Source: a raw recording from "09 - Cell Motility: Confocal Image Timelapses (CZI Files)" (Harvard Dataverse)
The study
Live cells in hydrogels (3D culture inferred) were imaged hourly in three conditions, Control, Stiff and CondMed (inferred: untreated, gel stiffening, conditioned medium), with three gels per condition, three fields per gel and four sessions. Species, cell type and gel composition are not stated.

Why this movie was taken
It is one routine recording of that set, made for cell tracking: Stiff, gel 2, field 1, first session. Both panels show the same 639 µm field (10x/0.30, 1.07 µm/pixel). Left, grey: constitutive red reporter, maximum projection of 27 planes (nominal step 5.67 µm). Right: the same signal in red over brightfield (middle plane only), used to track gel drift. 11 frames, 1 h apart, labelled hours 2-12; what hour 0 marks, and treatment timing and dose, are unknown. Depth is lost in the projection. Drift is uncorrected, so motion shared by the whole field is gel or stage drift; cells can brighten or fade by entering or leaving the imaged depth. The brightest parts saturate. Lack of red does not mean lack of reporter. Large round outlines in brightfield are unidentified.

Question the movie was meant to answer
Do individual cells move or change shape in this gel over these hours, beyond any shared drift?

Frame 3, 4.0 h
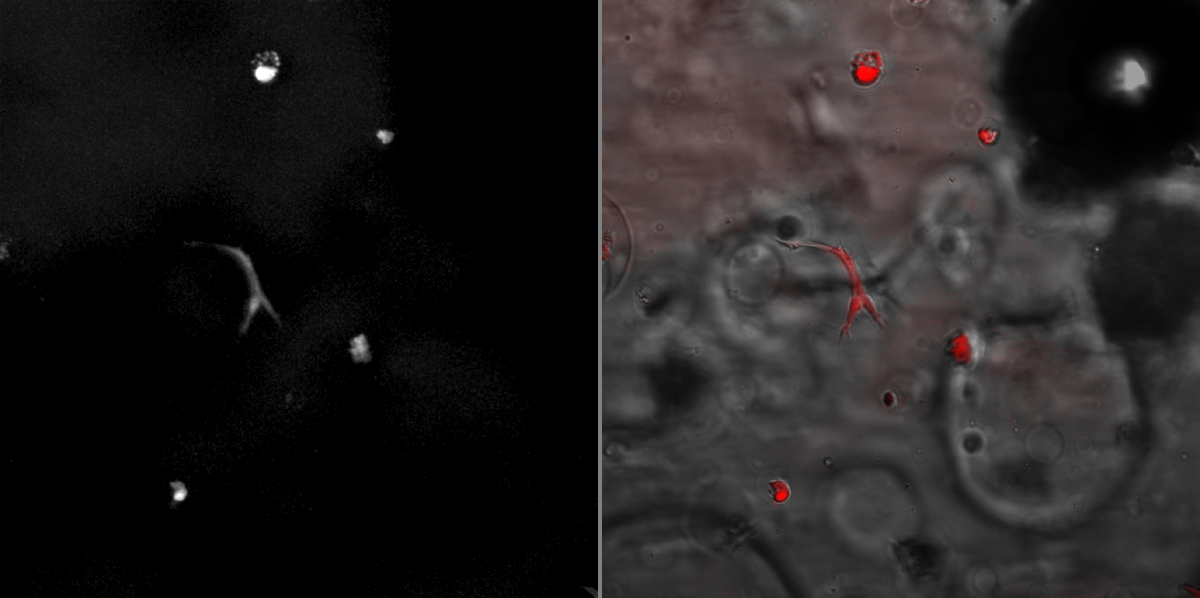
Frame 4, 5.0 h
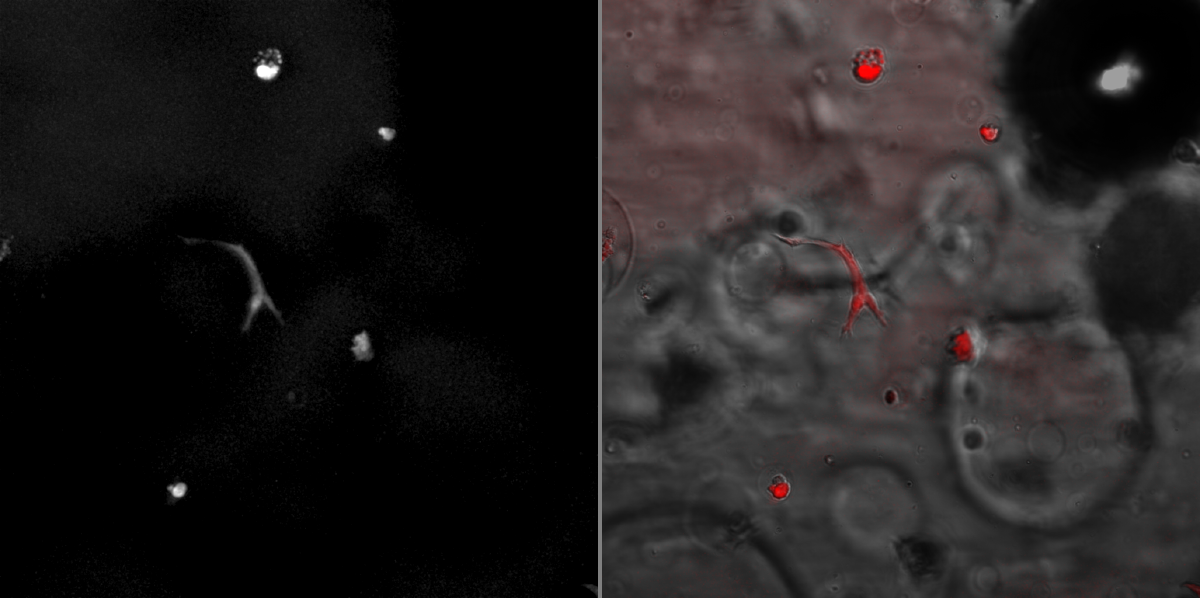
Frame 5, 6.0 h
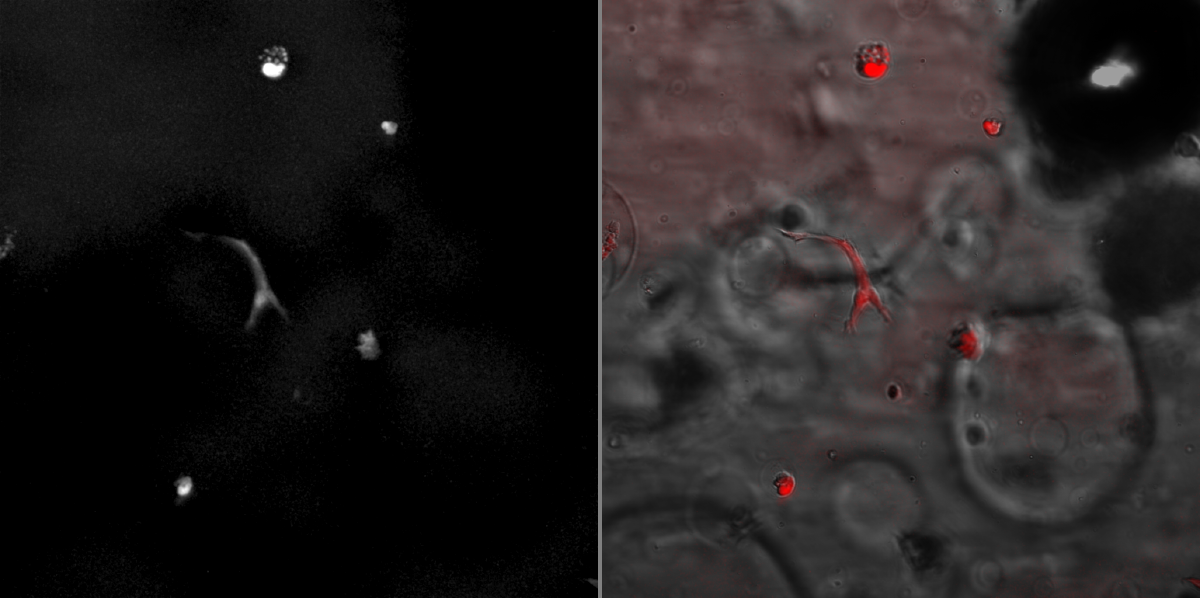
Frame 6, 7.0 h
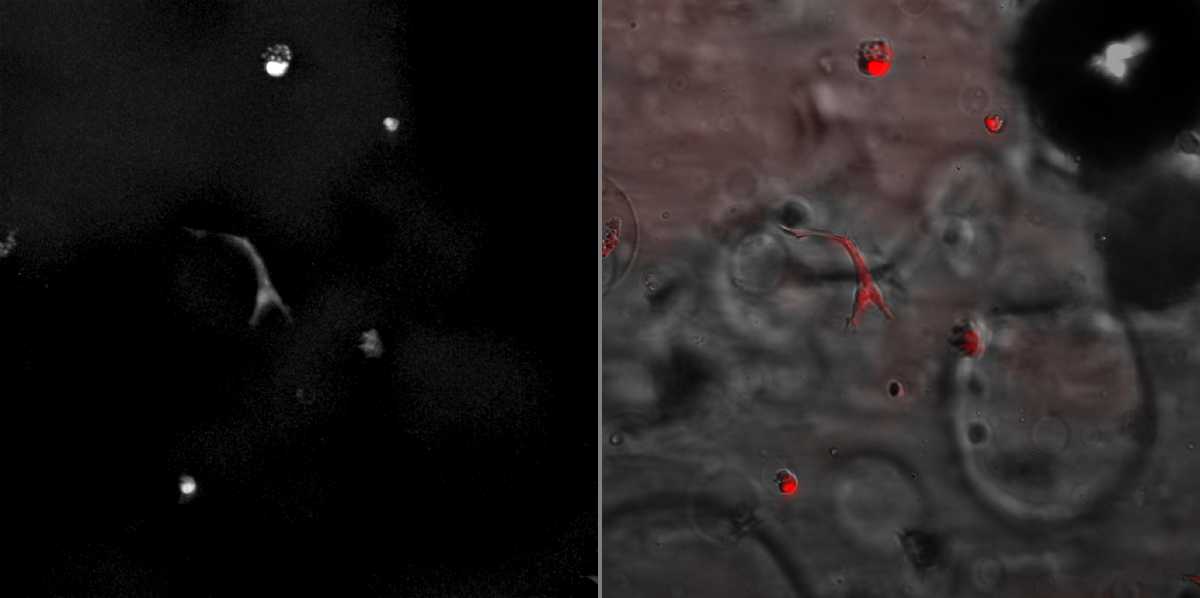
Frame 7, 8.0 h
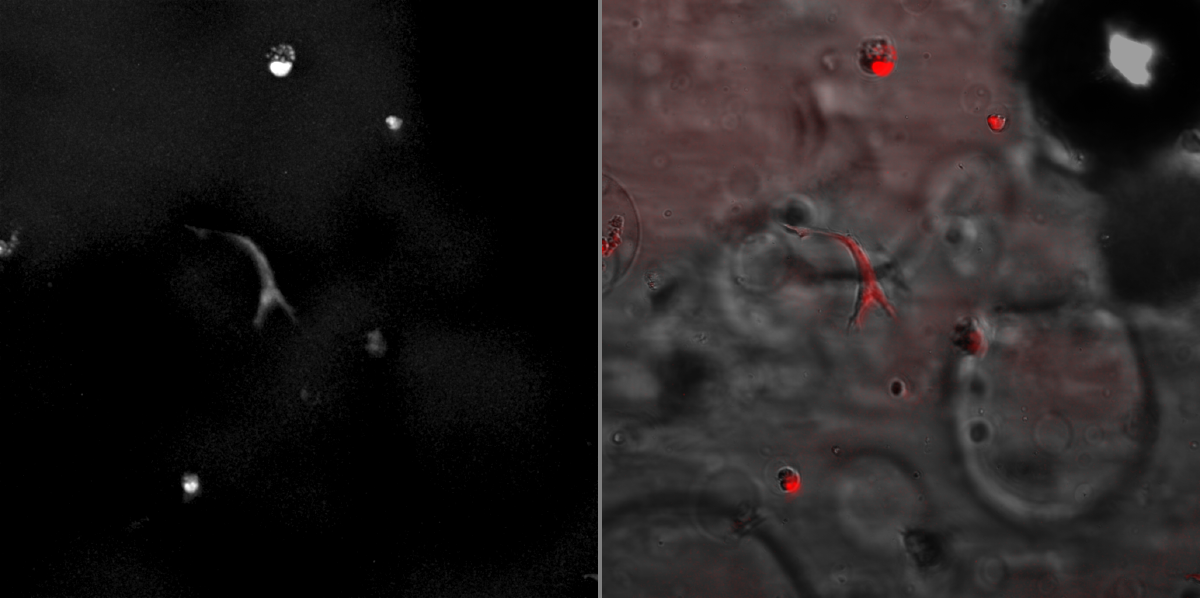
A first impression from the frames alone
A cell loses all detectable reporter while its body stays visible in the middle plane, which argues against departure from the imaged depth. The reporter peaks at 4 h and is undetectable by 12 h, while the small compact cell above it stays bright. In brightfield the body stays in place and changes from a smooth body with a bright rim (2-5 h) to a dark, ragged, granular one (9-12 h). The notes treated exit from the imaged depth as an equal alternative. However, the projection covers 27 planes at a nominal 5.67 µm, about 74 µm either side of the brightfield plane. A body still recognisable in that plane should lie well inside the stack. True loss of reporter, through membrane leakage, degradation or quenching in a dying cell, therefore becomes the better reading. The darkening and roughening of the body fit a change in the cell itself. Death is inferred, not seen.

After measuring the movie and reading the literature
Cell's fade is probably drift, not death
One cell in a gel appears to lose all its red label over eight hours, but a second cell in the same view fades about three to four hours later and the red of both shifts in the same way against their bodies, so a change in depth explains the fade better than death, although the depth data needed to prove it are not in the movie.

A compact cell on the rim of a large round body seems to lose its red reporter while its body stays in view. The first reader took this as true loss, probably death. The fade is real; death is not the better reading. The test that would settle it, the reporter's position through the z-stack, cannot be run: the files hold only a projection. Projecting a limited stack can itself produce this fade, since a cell leaving the stack dims to nothing while brightfield still shows its shadow.

The signal peaks at 4 h and falls smoothly to nothing by 12 h (115 to 0.2), unsaturated. The bright rim goes and the body looks ragged, but fine detail within it falls late.

Two of five trackable cells in this movie fade, not one. The top cell loses 75% of its signal, and 88% in unsaturated puncta, 3.5-4.1 h after the target and somewhat more steeply. In both, the red separates from the brightfield body by nearly one vector, (6.5, 7.2) and (6.8, 7.6) pixels at 8 h. Their largest offsets, 9.8 and 10.6 pixels, exceed those of the three cells that keep signal (1.2-7.3) and of all 24 objects tracked in five other movies (0.7-5.7). None of 27 whole objects there fades to the same degree, and this movie's brightfield changes most (0.22 against 0.53-0.90). Other reporter objects appear as these fade. Two cells dying separately would not be expected to share a vector (inference).

Several measurements go against a simple depth account. The target's red-free surround shows no clear defocus, although the top cell's loses a third of its sharpness while three others gain. Whole-field relative sharpness does not fall. Two cells that keep signal also have offsets of 6-7 pixels and one has none. The appearing lower-left fragment does not sharpen by measurement. If the nominal stack holds, tens of micrometres are needed. So the movement, if that is the cause, is uneven; refraction by round bodies may contribute. Mechanism is untested, and the claim covers these two cells only.

The reader's argument that a body seen in the middle plane lies well inside the stack is weak: the record says brightfield shows objects outside the imaged depth, and bodies without red are visible elsewhere.

No source paper was found. The nearest paper opened, PMC5943362, corrects 40 um of focus drift in yeast. Depth change about 0.75, death 0.12, light path 0.11: a probable imaging artefact of low interest.

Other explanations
1. True reporter loss in a dying cell: 0.12. For: complete loss of an unsaturated signal; body persists and looks ragged; no clear defocus around the target itself. Against: a second cell fades 3.5-4.1 h later; nearly the same red-brightfield vector in both; smooth 8 h loss. Not excluded.
2. Light-path change (a round body or refraction between objective and cell): 0.11. For: large round objects, a dark disc that clears at 10-12 h, non-rigid offset, no whole-field loss of sharpness. Against: the nearby long cell keeps 0.75 of its peak; the target's brightfield body is not displaced with its red. May contribute.
3. Bleaching or lamp/laser decline: 0.01. Against: 3 of 5 trackable cells keep 0.75-0.84 of peak. Background haze falls at 10-12 h, a moderate shared change that cannot give zero.
4. Display artefact, saturation or repeated frames: below 0.01. Target unsaturated; frames drift smoothly.

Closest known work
Nearest opened: PMC5943362 (passages read), focus drift in yeast time-lapse, correcting 40 um of drift over 24 h. Same: long live imaging, axial drift. Differs: yeast in a microfluidic device, no fading reporter, no gel. Left as new: nothing of biological weight; only that two cells here fade in sequence with a shared offset.
PMC5358112 (opened; keyword search matched no passage, abstract in a check used): fixed z-direction kidney culture for confocal time-lapse. Same: limiting z movement. Differs: organ culture, no fading cells.
PMC9980292 (opened; no keyword match; abstract only): lung fibroblasts in a synthetic 3D gel; no link to this dataset shown.
PMC10987646 (abstract only): NINJ1 and membrane rupture, a process the reader's reading could need; no evidence of it here.
Two searches for reporter loss as a death sign gave no closer case.

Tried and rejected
My first draft said the top cell fades about 5 h after the target; the lag fit gave 3.5-4.1 h, so that is corrected. First object photometry gave NaN and was repeated with clipping. A single focus drift with tilted-light parallax was rejected as a full account: offsets differ between cells. Uniform whole-field defocus was rejected: relative sharpness does not fall. Body sharpness in a check may be affected by removing the red overlay, so red-free surrounds were measured; they support blur for the top cell, not clearly for the target. Movement in um was not estimated.

